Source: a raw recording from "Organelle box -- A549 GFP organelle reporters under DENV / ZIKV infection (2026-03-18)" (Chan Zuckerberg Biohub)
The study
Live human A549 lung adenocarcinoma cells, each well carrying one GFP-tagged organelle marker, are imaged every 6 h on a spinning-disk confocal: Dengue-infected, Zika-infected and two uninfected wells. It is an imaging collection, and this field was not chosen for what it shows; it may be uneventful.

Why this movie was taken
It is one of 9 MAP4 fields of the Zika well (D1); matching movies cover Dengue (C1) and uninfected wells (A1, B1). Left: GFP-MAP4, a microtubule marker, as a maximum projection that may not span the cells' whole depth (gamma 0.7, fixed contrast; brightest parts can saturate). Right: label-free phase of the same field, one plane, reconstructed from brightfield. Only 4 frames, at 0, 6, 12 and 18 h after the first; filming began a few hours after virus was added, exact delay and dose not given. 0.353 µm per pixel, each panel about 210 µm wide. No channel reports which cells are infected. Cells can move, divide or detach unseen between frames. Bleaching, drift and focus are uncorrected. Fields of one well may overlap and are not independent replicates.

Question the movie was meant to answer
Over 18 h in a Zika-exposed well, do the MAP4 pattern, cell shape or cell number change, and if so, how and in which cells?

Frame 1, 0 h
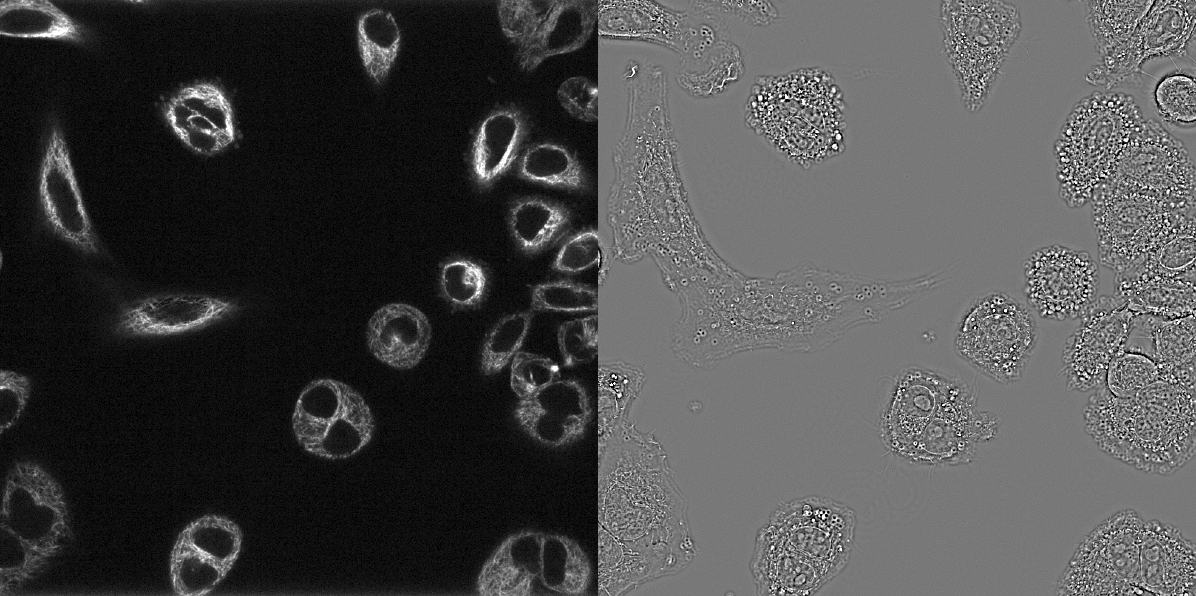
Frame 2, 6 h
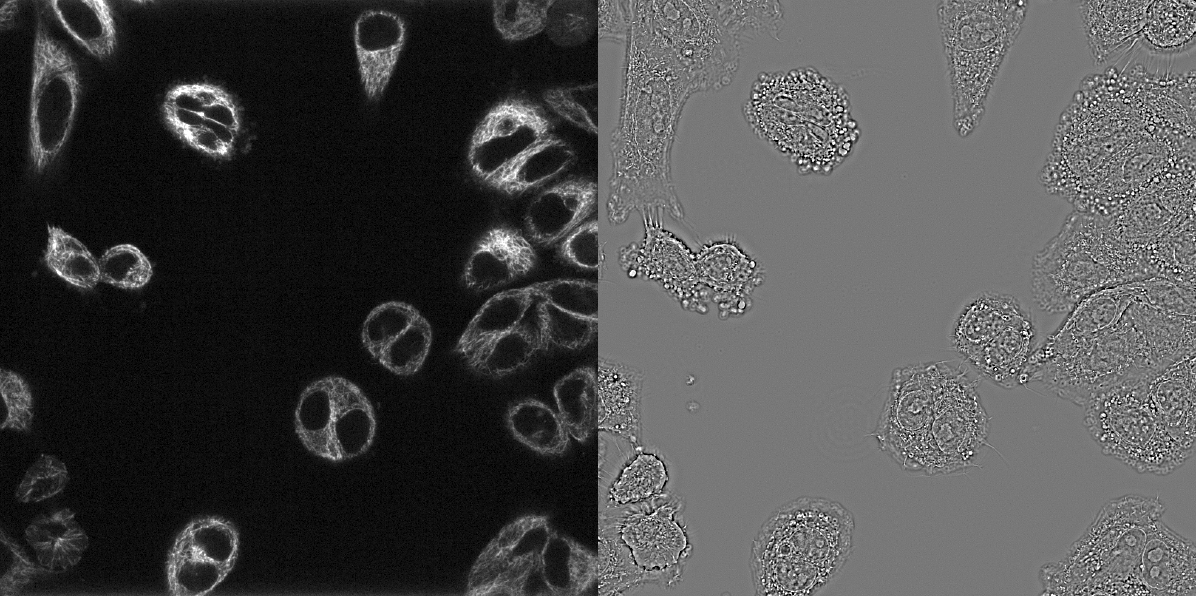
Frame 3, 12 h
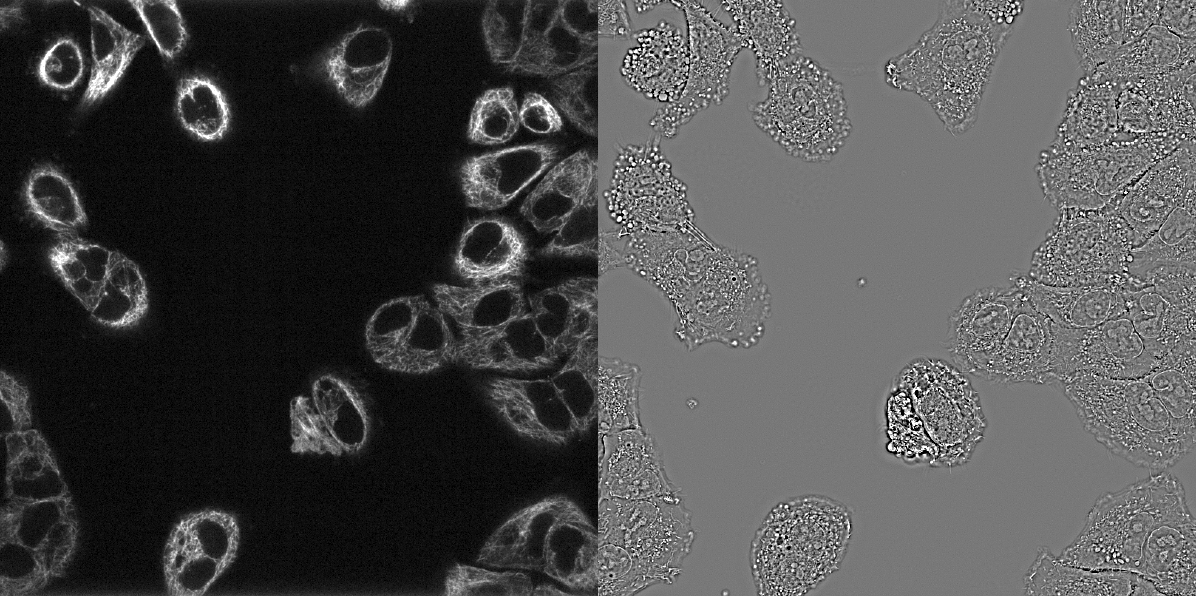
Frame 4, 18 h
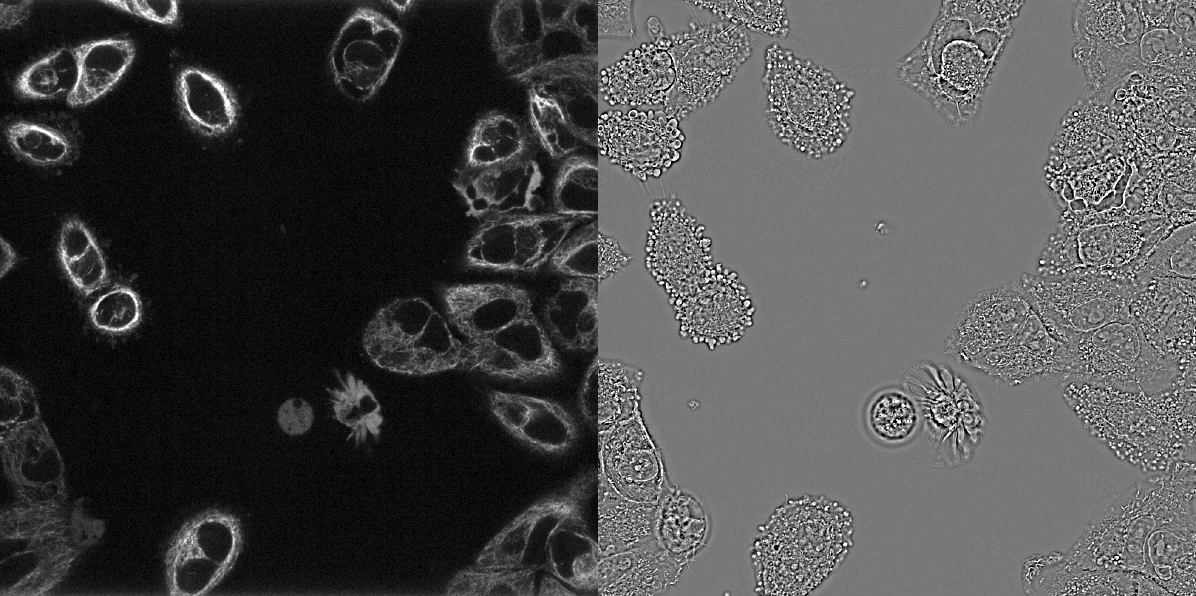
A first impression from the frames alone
Clear spaces separate a granular core with a MAP4-rimmed void from an outer microtubule shell. At 12 h this cell is spread, with a filament network beside its nuclear void. By 18 h smooth MAP4-free spaces surround a sharply bounded granular core about 14 µm across, while an outer shell of microtubules persists. Retained filaments argue against simple late death. One explanation is ER-derived vacuoles that swelled and fused around the cell's own nucleus, as reported for Zika in other cells. The other is an entotic vacuole around an engulfed neighbour. The earlier multi-field comparison found similar cores in the other two Zika fields and none in three uninfected fields, but with one well and no infection reporter the cause stays open.

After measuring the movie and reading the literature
Clear spaces open around a cell's probable nucleus
In a Zika-exposed well, one lung cell followed over 18 h, and about four similar cells in a second field, show large clear spaces between a granular core that probably holds the cell's own nucleus and an outer shell still carrying a microtubule marker, resembling the vacuoles already described for Zika virus.

The cause is untested: no label here shows DNA, ER, plasma membrane or virus, and frames are 6 h apart. What is seen is a change of form in one followed cell. Until 12 h it has one nucleus with nucleoli, and at 12 h a coarse granular mass just below. At 18 h clear spaces separate a sharply rimmed core, about 16 µm across (14.5-17.3 µm), from an outer MAP4 shell. The core repeats the 12 h arrangement, with a partly MAP4-rimmed void above and granules below.

Field ZIKV_1 overlaps this one and shows the same cell; GFP registers in 4 of 4 frames (r 0.70-0.93). A second acquisition makes an imaging fault unlikely, but removes that example as an independent repeat. The GFP is a maximum projection that may miss some depth, and phase is a single plane, so projection could superpose core and shell, and enclosure in three dimensions is not shown. It does not easily create the phase rims.

I infer vacuoles around the cell's own nucleus. Against certainty, MAP4 grey is equal in the void and the clear spaces (22-25), nucleoli are not clear in the core at 18 h, and the void's rim is incomplete. Engulfment is less likely, because the core keeps the cell's own layout and the touching neighbour survives, but it is not excluded.

About 4 similar cells occur in ZIKV_8 and 1 less clear cell in ZIKV_1, against 0 in one Dengue and two uninfected fields at 18 h. Scoring was not blind, cells were not totalled, and foam-like vacuolated material is present in the Dengue field and at one uninfected edge. A phase-rim score at 18 h was 12-23 in Zika fields and 2-4 in the others, but it did not separate them at 12 h, was 12 in ZIKV_1 at 0 h, and counts dying and rounded cells. A smooth-pocket score did not separate conditions. The Zika link is therefore plausible, from one well.

The record reports no phenotype. The nearest paper opened, review PMC6971992, describes ER-derived vacuoles and paraptosis-like death in Zika-infected cells; the original could not be opened. PMC13288479 describes one-sided replication vesicles with a microtubule cage around them and the nucleus in A549; whether these granules are such sites is unknown. What is left as new is the live MAP4 view in A549. One ZIKV_8 crescent had largely closed by 18 h, which may mean recovery or a focus change.

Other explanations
As explanations of the form: (a) Entosis or cell-in-cell, about 10%. For: round, sharply rimmed core; equal MAP4 grey means a pale host nucleus in a clear space is not strictly excluded. Against: the core repeats the cell's own layout, no crescent host nucleus is recognised, the touching neighbour survives. (b) A cell or debris lying over this one, superposed by projection, about 3%. For: GFP is a projection and phase one plane. Against: no donor seen; the single-plane phase shows rims and spaces inside the outline. (c) Core retraction in ordinary late death, about 6%. For: dying cells in the field, MAP4 mean grey falls. Against: spread outline and shell retained. (d) Imaging artefact, under 2%: two channels and a second acquisition agree.
As separate questions: membrane source other than ER (macropinosomes, lysosomes), about 50%, untested; cause other than Zika, such as a well effect or stress, about 35%, because there is one well and no reporter.

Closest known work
Nearest opened: PMC6971992 (review, passages read), which says time-lapse and electron microscopy showed extensive ER-derived vacuoles in Zika-infected cells, leading to paraptosis-like death. Same: large vacuoles, Zika exposure. Differs: no MAP4; here infection and ER origin are untested. It cites Monel 2017, PMC5470047, which could not be opened. PMC9555206 (passages read): describes that work in HeLa, fibroblasts and astrocytes, and vacuoles in neural progenitors. PMC7508361 (passages read): vacuolization in Zika-infected myoblasts. PMC13288479 (passages read): in Zika-infected A549, replication vesicles gather on one side of the nucleus with a microtubule cage around both; same cell line, fixed cells, giant vacuoles not described in the passages read. PMC7349056 (keyword passages): A549 with Zika show shrinkage and blebbing; no vacuole passage returned. PMC11496782 (passages read): Japanese encephalitis virus in Vero cells, label-free perinuclear membranes, not this form. PMC10907354 (search opening only): entosis gives a crescent host nucleus. LEFT AS NEW: only the live MAP4 view in A549 of a core and shell separated by clear spaces.

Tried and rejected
Threshold segmentation of the nuclear void leaked at 12 h and 18 h and at several thresholds, so no nuclear size change is claimed. Whole-cell MAP4 mask failed at 12 h. The smooth-pocket score failed to separate conditions. Small-template matching was weak; whole-overlap GFP correlation succeeded. ZIKV_1's lower-left cell was rejected as an independent repeat. Not run: blind scoring, total cell counts and a per-cell frequency test. One example crop in a check (ZIKV_8, third pair) shows different cells over time and is not used as a time course.

